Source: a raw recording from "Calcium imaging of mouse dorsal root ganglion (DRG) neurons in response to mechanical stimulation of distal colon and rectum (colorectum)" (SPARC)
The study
The authors image calcium in whole mouse dorsal root ganglia (DRG) still connected to the colorectum ex vivo, to learn which sensory neurons respond to mechanical and chemical stimulation of the gut and where they lie.

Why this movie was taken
It is one of many recordings, across ganglia, mice and stimuli, and was not chosen for what it shows; it may be uneventful. It shows the L6 DRG of mouse 20200602 (male, 26.4 weeks, zymosan group). The stimulus, read from the file name, is fluid flow along the colorectal lining (mucosal shear); onset times are not recorded. VGLUT2 neurons express GCaMP6f (brighter when calcium rises); only a small share of a ganglion's neurons serve the colon. Widefield. Top: fluorescence as deposited, reduced in size. Bottom: same field, aligned, each spot's rise over its baseline relative to its surroundings (black none, white 4%), lightly smoothed in space and time. It hides field-wide changes; focus shifts, movement or drifting debris can light it up, and rings or crescents during shifts are probably dust. 175 frames, one in 12 of 2100, over about 35 s (timed from this mouse's other recordings), so brief events can be missed. Scale not recorded.

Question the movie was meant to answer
Do any neurons in this ganglion change their calcium signal during the recording with mucosal shear, and if so which, when and for how long?

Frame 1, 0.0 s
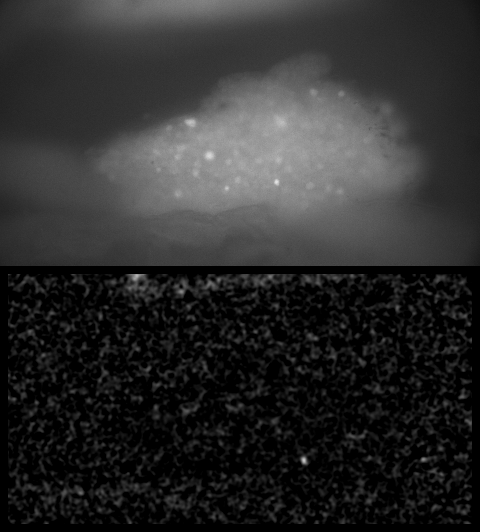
The L6 dorsal root ganglion holds the cell bodies of sensory neurons whose axons run to the periphery, a small share of them to the colorectum, and centrally to the spinal cord. When fluid shears the mucosa, mechanically sensitive endings can depolarize and fire. Spikes reaching the soma open voltage-gated calcium channels, and GCaMP6f in the VGLUT2 neurons brightens; in other preparations its signal rises within tens to hundreds of milliseconds and decays more slowly. The recording asks whether shear drives any of these somata. The zymosan group presumably models colorectal sensitization, but one ganglion cannot show that effect.

At the start, the ganglion appears mostly quiet. A few dozen somata stand out from the diffuse glow of deeper, out-of-focus neurons and neuropil. Their steady brightness may reflect indicator expression, depth, resting calcium or poor health, so it does not by itself indicate firing. The rise map shows one compact, soma-sized spot in the lower part of the ganglion, near a dim cell body but not clearly matched to it. This could be a neuron already elevated, perhaps spontaneously active, or a small drifting particle; its time course should help decide. The brighter patch at the map's top edge lies outside the ganglion, so it is unlikely to be neuronal.

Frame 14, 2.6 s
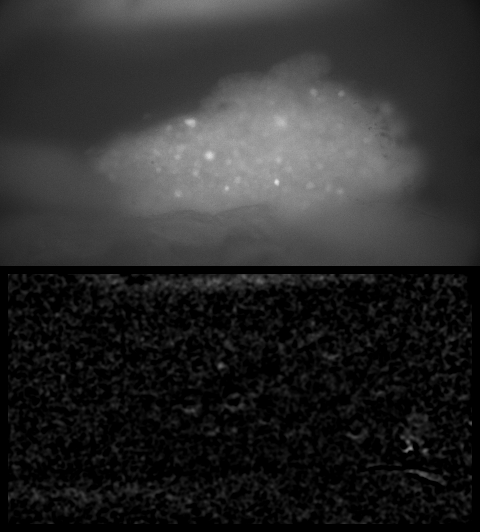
Over these 2.6 s, no VGLUT2 neuron shows a sustained calcium rise, so shear, if it has begun, has not yet visibly recruited this ganglion. One neuron in the lower ganglion is probably finishing a brief transient. Its signal halves in about 0.5 s and sinks into the background by about 1.6 s, without drifting, and the raw fluorescence there falls by about 3% with it. In this preparation single spikes usually raise GCaMP6f by more than 3%, with recovery in 1 to 2 s (PMC6513768), so one or a few spikes would be enough. The same spot flashes in other recordings of this ganglion, which favours a fixed, dim or deeper cell over a passing particle, although no distinct soma stands out there.

The newest signal, at the ganglion's right margin, is an irregular patch with thin streaks running just below the tissue. It looks more like shifting connective tissue or debris than round somata filling with calcium. A faint dot near the upper-left margin begins to rise only after about 2.2 s. The bright somata hold steady, suggesting stable resting calcium or indicator level.

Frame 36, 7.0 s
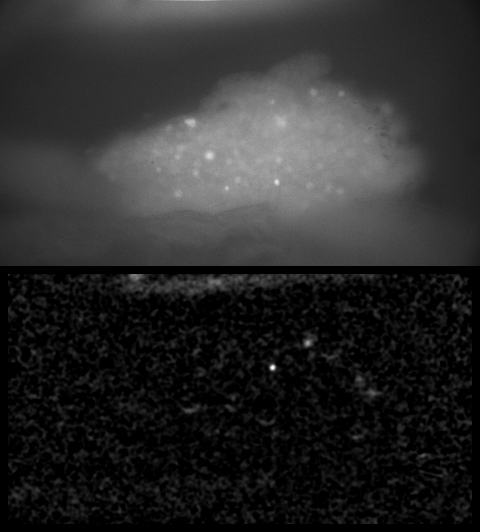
One VGLUT2 neuron in the upper-middle ganglion has switched from silent to active. Its calcium climbs within about half a second from 4.8 s, and its small soma, which did not stand out before, holds an increase of roughly 10% through 7.0 s. A plateau this long fits repeated spikes opening voltage-gated calcium channels. It starts more than a second before the ganglion's first small jolts, at about 6.4 s, so it was probably not triggered by whatever moved the tissue.

Those jolts may mark the gut being stimulated, but flow itself is not visible. Two other sites brighten with them: a spot at the upper edge from 6.6 s and a diffuse patch near the right-hand specks from about 6.8 s. Both sites also brighten in step with gut distension in another recording of this plane, so they may be colorectal afferents, although coincident movement calls for caution.

Three more sites fire briefly, before or around this time. The lower-ganglion site flashes again from 5.4 s and fades by about 6.4 s; a spot near the upper-left margin peaks at 3.4 s; and a central spot peaks at 4.4 s and again at 6.2 s. Their fixed positions suggest neurons with ongoing activity.

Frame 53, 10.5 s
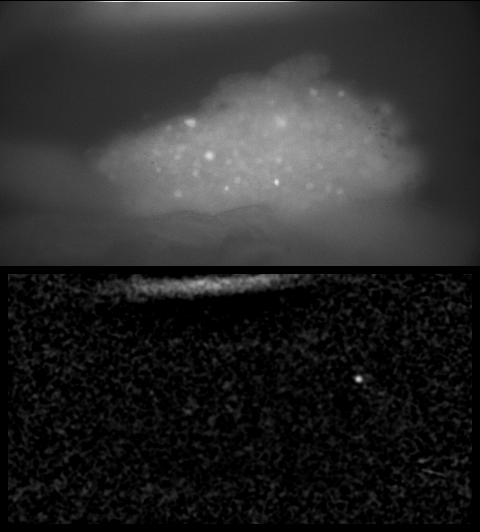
The upper-middle neuron's calcium now falls most of the way back to baseline, ending an event of about 5.5 s. Its soma stays strongly elevated until 8.2 s, weakens by 8.9 s, lingers through about 10 s and is nearly lost in the diffuse glow by 10.5 s. Firing probably sustained calcium entry for over 3 s, then stopped or slowed while pumps and buffers cleared the calcium; one brief spike volley would probably decay sooner.

A second cell, beside the right-hand specks, is probably firing. A diffuse patch there brightens at 7.4 to 7.6 s and 8.5 s, then condenses into a compact, soma-sized spot that holds a plateau from 9.1 s through 10.5 s. It was silent until the ganglion first moved, and it follows distension steps in another recording, so it is a good candidate for a shear-driven colorectal afferent. The neighbouring specks may have added to the early diffuse patch.

The upper-edge site stays elevated until about 8.0 s and drops by 8.2 s. Its short burst, begun with the first movement, would fit a rapidly adapting gut afferent, although a transient shift could contribute.

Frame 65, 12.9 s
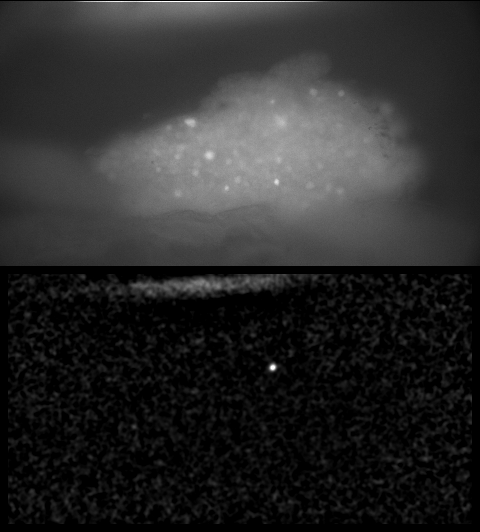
The upper-middle VGLUT2 neuron appears to be firing again. Its soma, nearly lost in the diffuse glow at 10.5 s, starts to rise at about 11.4 s, is clear by 11.7 s and strengthens through 12.9 s. A climb lasting more than a second suggests that repeated spikes are adding calcium faster than pumps and buffers remove it, although smoothing blurs the onset. Recovery followed by reactivation also argues against injury-related calcium overload. With onsets about 6.5 s apart, the cell may be bursting spontaneously or driven intermittently; two events cannot establish a rhythm.

The right-hand cell holds its plateau through about 11.1 s, then falls close to background by 11.9 s. Its strongest phase has lasted about 2 s, and its activity about 5 s in all since the first diffuse rise. It goes quiet while the ganglion keeps moving, so movement alone does not explain its signal. The bright resting somata remain steady, so visible activity is still confined to isolated cells.

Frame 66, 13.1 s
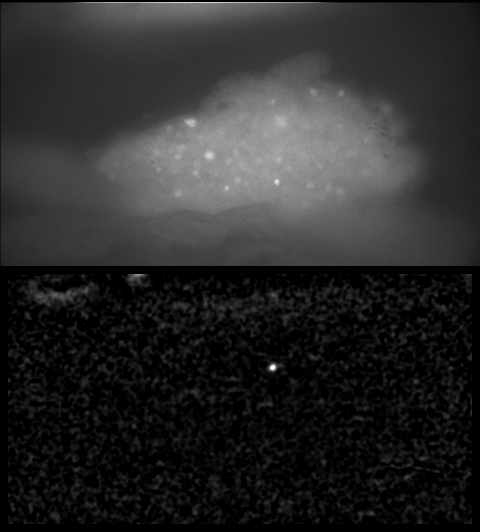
The upper-middle VGLUT2 neuron stays active, and its second calcium rise holds through these 0.2 s with no sign yet of decay. Its small soma remains distinct in the fluorescence, and the matching rise is as compact and strong as before. Calcium entry is probably still keeping pace with clearance, though GCaMP6f's slow decay could hold the signal this long even if spiking had just stopped.

The tissue seems to have shifted slightly: thin streaks return just below the ganglion's right margin, where they appeared earlier, and the broad band beyond its upper edge largely disappears. Neither change is neuronal. The active soma keeps its position and round shape through this disturbance, which strengthens the case for a real calcium signal. A very faint dot in the left part of the ganglion stays in place but weakens toward noise, so I would not count it. No other neuron joins in. Because the ganglion had been moving since about 6.4 s, this shift is unlikely to mark the start of shear.

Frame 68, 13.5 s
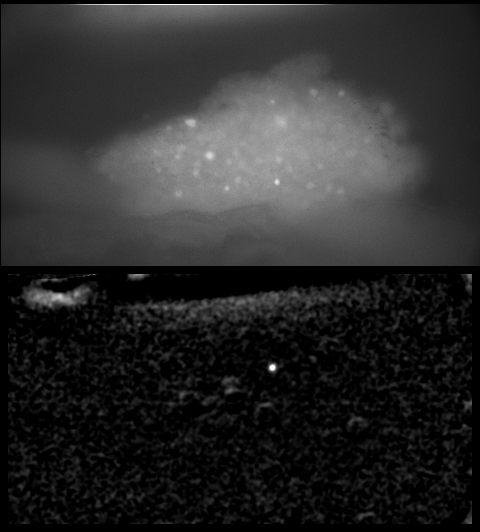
The upper-middle VGLUT2 neuron remains active while the ganglion seems to shift again beneath the optics. Its soma stays distinct, and its calcium rise is still compact and slightly stronger at 13.5 s than at 13.1 s, about 2 s after this second event began. Repeated firing is the likeliest support, with slow calcium clearance and GCaMP6f decay helping to hold the signal up.

No further neuron is convincingly recruited. Faint arcs appear abruptly by 13.3 s among cells to the left of the active soma, together with broad bands beyond the ganglion's upper edge. Their shared onset, paired bright and dark edges and poor match to cell bodies point to movement against dust or uneven background, not calcium entry. The right-hand site beside the specks stays dark through this shift, so displacing the specks is not enough to produce its earlier signal; that supports a neuron there. The ganglion had already been moving for several seconds, so this jolt does not time shear onset.

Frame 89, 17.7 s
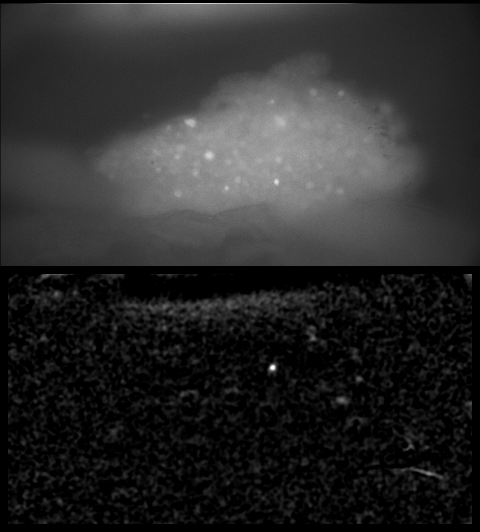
The upper-middle VGLUT2 neuron stays active, and its second calcium event has now lasted about 6 s, slightly longer than the first. Its fluorescence peaks about 12% above rest near 14 s, then sags gently to about 10% by 17.7 s. GCaMP6f's decay alone would not hold such a plateau, so continued firing, perhaps slowing a little, is the best explanation.

The right-hand cell beside the specks fires again: a compact signal reappears by 14.3 s, peaks at 14.7 s and has a second, smaller peak near 16 s before fading by 16.5 s. It returns at the earlier site, again with a soma-like outline, as expected of a neuron driven intermittently.

The central site also reactivates, with one peak at 14.7 s and another at 15.7 s, then is lost by 16.3 s. Paired peaks in one place suggest separate short spike groups in a dim cell rather than a passing particle.

The arcs among the left-hand cells fade by 17.7 s and streaks sharpen below the right margin from 16.3 s, so tissue movement continues. A broader patch below and to the left of the right-hand cell grows from 16.3 s and remains unconfirmed.

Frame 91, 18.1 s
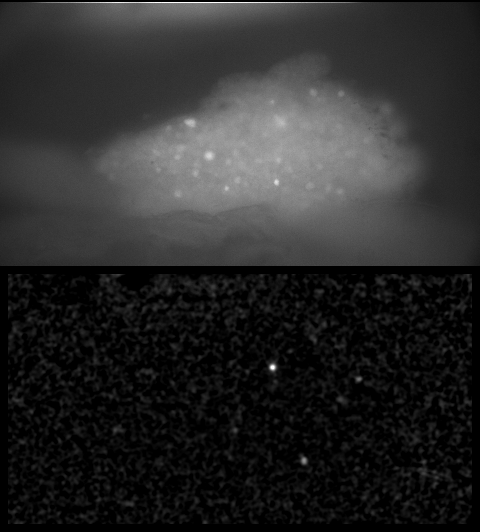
The upper-middle VGLUT2 neuron keeps its calcium high, and its second event has now lasted more than 6 s. Its rise is still compact and strong at 18.1 s, so ongoing firing remains the best explanation.

The lower-ganglion cell fires again. Its spot is near background until 17.7 s, clear at 17.9 s and slightly brighter at 18.1 s. The place matches the flashes at the start and near 5.6 s, which favours a fixed neuron firing repeatedly over a particle, although the spot sits beside a dim soma rather than clearly on it. So fast a rise fits calcium entry from one or a few spikes.

The right-hand cell gives a brief, weaker signal at the same time, peaking at 17.9 s, in the place where it fired earlier; a short spike group would fit. The broader patch below it weakens. The streaks and upper-edge band fade together as the tissue probably resettles, so some of the fading near the specks may be movement.

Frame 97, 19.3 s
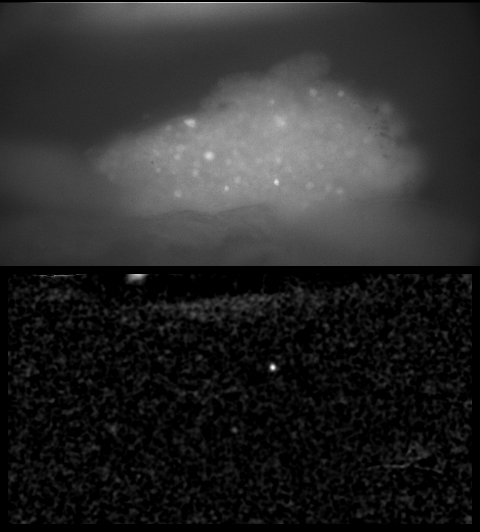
The upper-middle VGLUT2 neuron keeps its calcium elevated, extending its second event to almost 8 s, but the signal is sagging. It falls by about a tenth between 18.1 and 19.3 s, continuing a slow decline since about 14 s. Steadily bright somata change little over this time, so defocus is not the main cause; firing may have slowed without stopping.

The lower-ganglion cell did not stay active: its signal weakens in place by 18.3 s, is faint at 18.5 s and sinks toward background by 18.9 s. About a second of elevation fits one or a few spikes followed by quick calcium clearance, unlike its neighbour's sustained plateau. The right-hand cell falls silent too, by 18.5 s.

Streaks return below the right margin by 19.1 s and the upper-edge band by 19.3 s, pointing to renewed tissue movement. The central site flickers at 19.1 to 19.3 s in the same place as its earlier peaks, probably another small transient, though close to noise.

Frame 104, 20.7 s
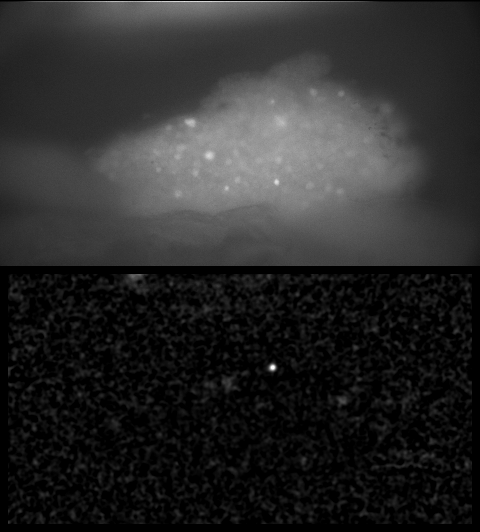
The upper-middle VGLUT2 neuron is still active, and its second calcium event has now lasted about 9 s, well beyond the first. Its rise reaches a low at 19.7 s, then recovers between 20.1 and 20.7 s. Bright somata dim slightly at that moment as the tissue jolts, so movement probably deepened the dip, but the slow sag before it and the recovery after it suggest that firing first slowed and then picked up.

The right-hand cell beside the specks fires again. It is faint at 19.5 s, bright and soma-sized from 19.7 to 20.1 s, fading by 20.3 s and nearly gone by 20.7 s. A fast rise with a slower fall fits a short spike burst, and it is the same site that fired earlier. The coincident jolt could add to it, but similar movement at other times left the site dark.

Diffuse patches left of the active neuron and in the right half emerge late, too broad to count as recruited somata.

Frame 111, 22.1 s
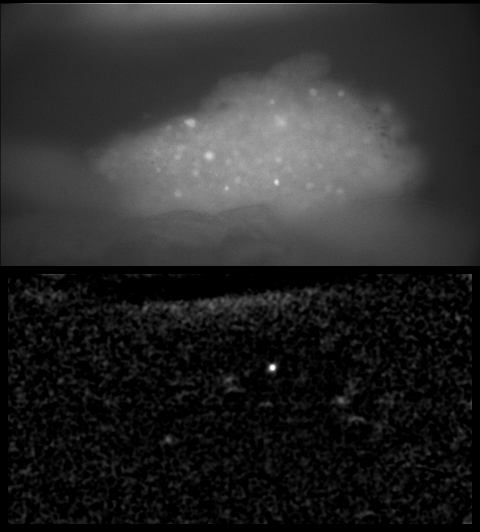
The upper-middle VGLUT2 neuron keeps its calcium high, and its second event now exceeds 10 s. The rise strengthens slightly, regaining about a tenth of its size by 22 s even as the tissue moves, so renewed or faster firing is the best explanation.

The lower-ganglion cell fires briefly once more. Its spot is weak at 20.7 s, bright at 20.9 and 21.1 s, weaker by 21.5 s and close to background by 21.9 s. The fast rise and slower fall, in the same place as the flash near 18 s and without drift, fit one or a few spikes followed by calcium clearance. A passing particle would be unlikely to return repeatedly to one spot with the same time course, so this is probably a dim or deeper neuron.

From 21.9 s the upper-edge band returns, and the diffuse patches left of the active neuron and on the right gain arcs, pointing to movement. A faint lower-left spot emerges then too, so it does not yet count as recruited.

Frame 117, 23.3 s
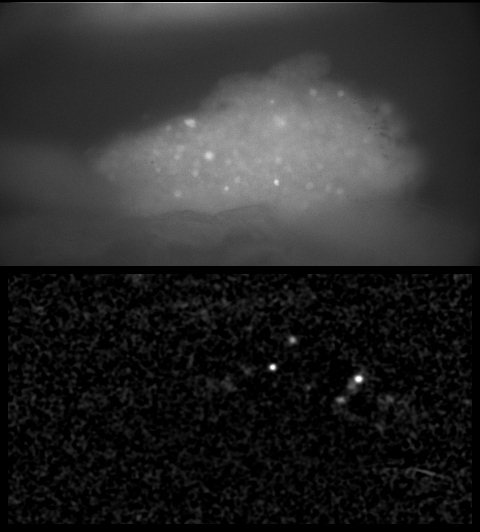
The right-hand cell beside the specks is now firing at its strongest, alongside the upper-middle neuron. Its compact spot appears by 22.3 s and climbs in place until, at 23.1 to 23.3 s, it rivals the upper-middle neuron. A climb of about a second fits spikes arriving faster than calcium can be cleared. It occupies the site that fired several times before, and it keeps growing as the upper-edge band fades, so a repeatedly driven neuron is more likely than a shifting speck.

A further cell may be joining in above and to the right of the upper-middle neuron: a weaker soma-sized spot emerges around 22.7 s and strengthens through 23.3 s. This site, like the right-hand one, brightens with gut distension in another recording of this plane, so both could be colorectal afferents. Neither stands out as a distinct soma at rest, as a deep or dim cell would not.

The upper-middle VGLUT2 neuron remains elevated, its second event now almost 12 s long and only slightly weaker by the end. The faint lower-left spot is lost by about 22.7 s, and streaks return below the right margin at 23.3 s, so tissue movement continues.

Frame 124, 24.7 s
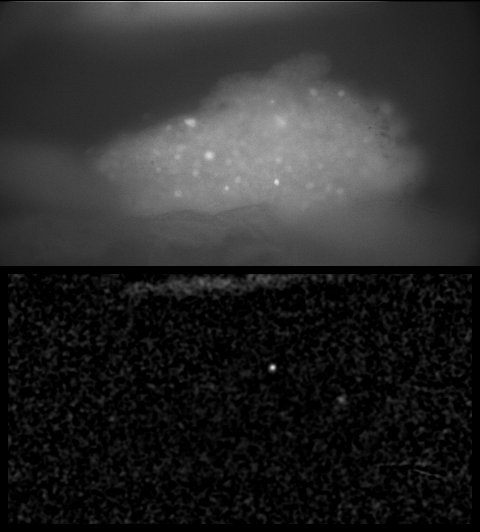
The upper-middle VGLUT2 neuron stays elevated, about 13 s into its second event, but its calcium is now starting down. Its rise shrinks steadily, by about a quarter between 23.3 and 24.7 s, while its soma keeps its place and shape. Bright resting somata do not dim with it, so firing is probably slowing and calcium entry no longer fully matches clearance.

The other two active sites also fall. The spot above and to the right of this neuron is lost by 24.1 s. The right-hand cell stays strong to 23.5 s, drops by 23.9 s, lingers at a lower level to about 24.3 s and is nearly gone by 24.7 s. Calcium clearance after spike bursts explains both; the streaks below the right margin strengthen over the same period, so movement may have contributed, but the two sites do not fall in parallel with the tissue's displacements.

A broader patch below and to the left of the right-hand cell persists without a clear soma and remains unconfirmed. The upper-edge band returns by 24.7 s, so movement continues.

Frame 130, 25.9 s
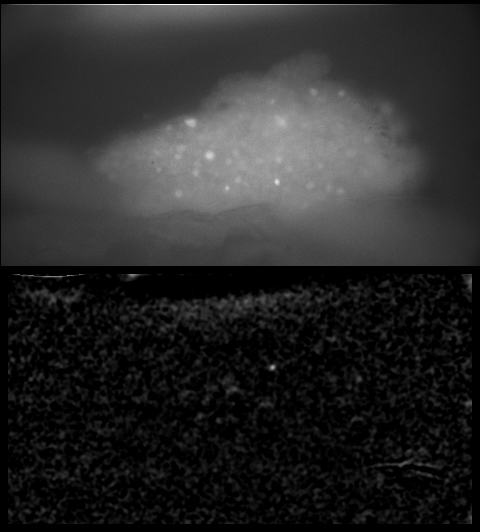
The upper-middle VGLUT2 neuron's calcium keeps declining, about 14 s into its second event. Its rise stays compact and fixed but shrinks smoothly, losing about a quarter more between 24.7 and 25.9 s, and the soma stands out less from the surrounding glow. The fall began near 23 s, before the larger tissue shift at the end of this interval, and bright somata do not dim in parallel, so it is unlikely to be defocus. It is slower than the fall that ended the first event, which suggests that firing is tapering off rather than stopping outright, with pumps and buffers gradually outpacing calcium entry.

The broader patch on the right fades in place and is lost by about 25.4 s. Without a distinct soma, it remains unconfirmed. The right-hand cell is quiet for most of the interval. At 25.9 s the whole preparation moves, as patches and arcs return left of the active neuron and streaks sharpen below the right margin. No other neuron is clearly recruited.

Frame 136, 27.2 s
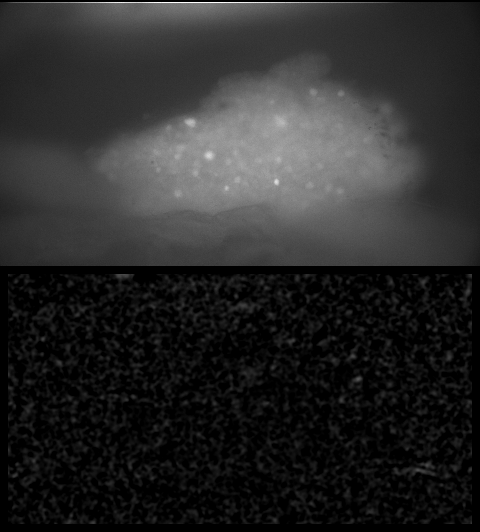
The upper-middle VGLUT2 neuron's second event is nearly over, some 15 s after it began. Its rise weakens in place through 26.4 and 26.6 s, is faint at 27.0 s and almost lost in the map by 27.2 s, although the fluorescence itself is still about 4% above its resting level. The upper-edge band disappears and returns during this decline, but the cell does not recover with it, so movement is not the main cause. Having lasted more than 4 s since about 23 s, the decline is longer than the roughly 2.5 s fall of the first event. Slower clearance is possible, but gradually thinning spikes would explain it more simply.

The right-hand cell beside the specks fires again as this neuron fades, rising by 26.0 s, peaking at 26.2 to 26.4 s, with a second small rise near 27.0 s. It is the site that fired near 9, 20 and 23 s, and its independence from its neighbour's decline argues against a shared shift. With no distinct resting soma it is still less certain than the upper-middle neuron.

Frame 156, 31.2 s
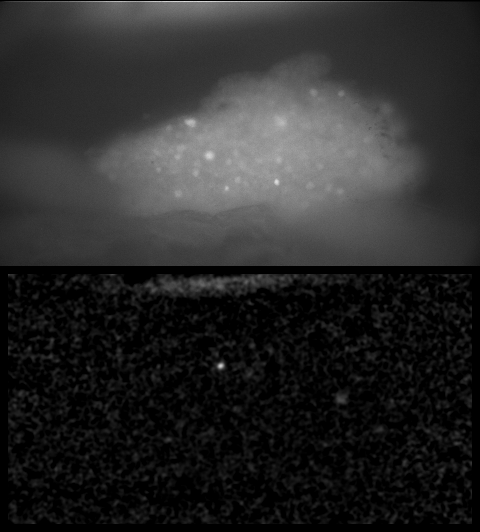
The upper-middle VGLUT2 neuron finishes clearing its calcium and then rests. Its fluorescence keeps sliding until about 29 s, although the map loses it by 28 s, then stays at baseline through 31.2 s. From its first weakening, the second event took about 6 s to subside, which fits firing that tapered off. The first pause lasted only about a second, so a regular rhythm looks less likely.

Another cell near the ganglion's upper-left margin is switching on. Its soma-sized spot is absent at 29.8 s, faint at 30.6 s and strong in the same place at 31.2 s. It is the site that peaked near 3.4 s, and it is active in other recordings of this plane, so a dim neuron is more likely than a displaced fleck, even though a dark fleck lies nearby and no distinct soma is visible.

The right-hand cell fires a further transient, peaking near 29.4 s, then fades until it is nearly lost by 31.2 s; a weaker patch below it persists. The ganglion's jolting dies down towards the end of the interval, as though the stimulus were ending, though flow itself cannot be seen.

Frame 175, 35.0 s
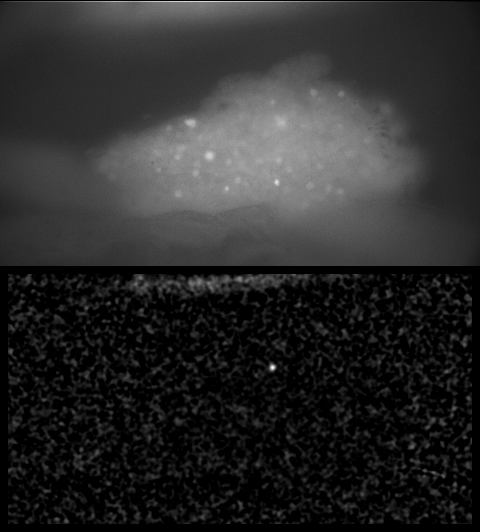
The upper-middle VGLUT2 neuron is switching on for a third time. Its signal is faint from about 33.4 s, clear at 34.4 s and strong at 35.0 s, when the small soma again stands out from the glow, as expected if renewed spiking is loading calcium. The ganglion has been much steadier since about 31.5 s, so neither movement nor continuing stimulation is an obvious cause. The recording stops before any decay.

The right-hand cell, by contrast, is silent from about 31.6 s onward, as it was before the tissue first moved near 6.4 s. The upper-left cell stays active in waves, peaking at 31.4 s and rising again to smaller peaks near 32.4 and 34.0 s before fading. The central site flashes near 31.8 s, and the lower-ganglion cell gives another brief transient near 32.8 s, at its usual place.

Overall, two patterns separate. The right-hand cell fires only while the preparation moves and is the best candidate for a shear-driven colorectal afferent. The upper-middle, lower, central and upper-left cells also fire outside that period, so much of their activity is probably ongoing. Without a recorded shear onset, this division rests on movement as a stand-in for stimulation.

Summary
Sensory neurons in the L6 DRG carry signals from the periphery to the spinal cord. When spikes reach the soma, calcium enters through voltage-gated channels and GCaMP6f brightens; when firing stops, pumps and buffers bring calcium down.

Most VGLUT2 somata held steady. One small upper-middle neuron rose by about 10% from 4.8 s and fell from 8.2 s to near baseline by 10.5 s. It rose again from about 11.4 s, held a wavering plateau, tapered from about 23 s and reached rest near 29 s. A third rise began near 33.4 s and was unfinished at 35.0 s.

Dimmer cells fired repeatedly at fixed places. A right-hand cell beside dark specks was silent until about 6.8 s, fired several bursts and was silent again from 31.6 s. An upper-edge site fired from 6.6 to 8 s. Lower, central and upper-left sites fired briefly both before 6 s and after 31 s. None has a distinct resting soma, but all five recur at the same places in other recordings of this plane, as fixed neurons would. The ganglion itself was steady until about 6.4 s, jolted until about 31 s and then steadied.

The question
Yes, several neurons change their calcium signal. The clearest is the upper-middle cell (about 5–10 s, 11–29 s and 33 s to the end). The right-hand cell fires near 7–12, 14–16, 18, 20, 22–24.5, 26–27 and 29–30 s; the upper-edge site near 7–8 s. The lower site flashes at 0, 5.5, 18, 21 and 33 s.

Shear onset is not recorded. If the tissue's movement marks the stimulus, the right-hand cell, and probably the upper-edge site, are the best shear responders. Both are silent before movement, and both brighten in step with probable distension in another recording, so they are probably colorectal afferents. The upper-middle cell rises over a second before movement, rises again after it subsides, and is silent in that distension recording, so shear is not its obvious driver. Movement could add to signals near the specks, but displacement explains only a small part of the right-hand cell's signal. Field-wide or very brief responses could be missed.

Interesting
1. The right-hand and upper-edge cells appear to respond to both flow and distension, the profile of muscular-mucosal afferents, which are about 18% of colorectal afferents in L6 in earlier work with this preparation (PMC6513768). One fires in bursts throughout, the other only at the start, so they may adapt differently. Confidence is moderate: flow timing is inferred. Repeated, timed flow and distension trials with retrograde labelling from the colon would test it.

2. The upper-middle neuron alternates long plateaus with pauses of about 1 s and then about 4 s. Its first event ends in about 2.5 s, while the second tapers over about 6 s, so firing may have faded rather than stopped. I am confident of the alternation, not its cause. In inflamed mice, lidocaine on the nerve silenced spontaneous DRG activity that originated peripherally (PMC11017743); the same block here would separate peripheral drive from bursting in the soma.

3. The lower-ganglion cell gives five similar transients of about 3–4%, at irregular intervals, that rise within about 0.2 s and halve in about 0.6 s. In this preparation single spikes give rises of that order (PMC6513768), so it may be firing one or a few spikes at a time, independently of flow. Confidence is moderate for a neuron and low for spike number. Full-rate traces with simultaneous intracellular recording, and tetrodotoxin, would help.

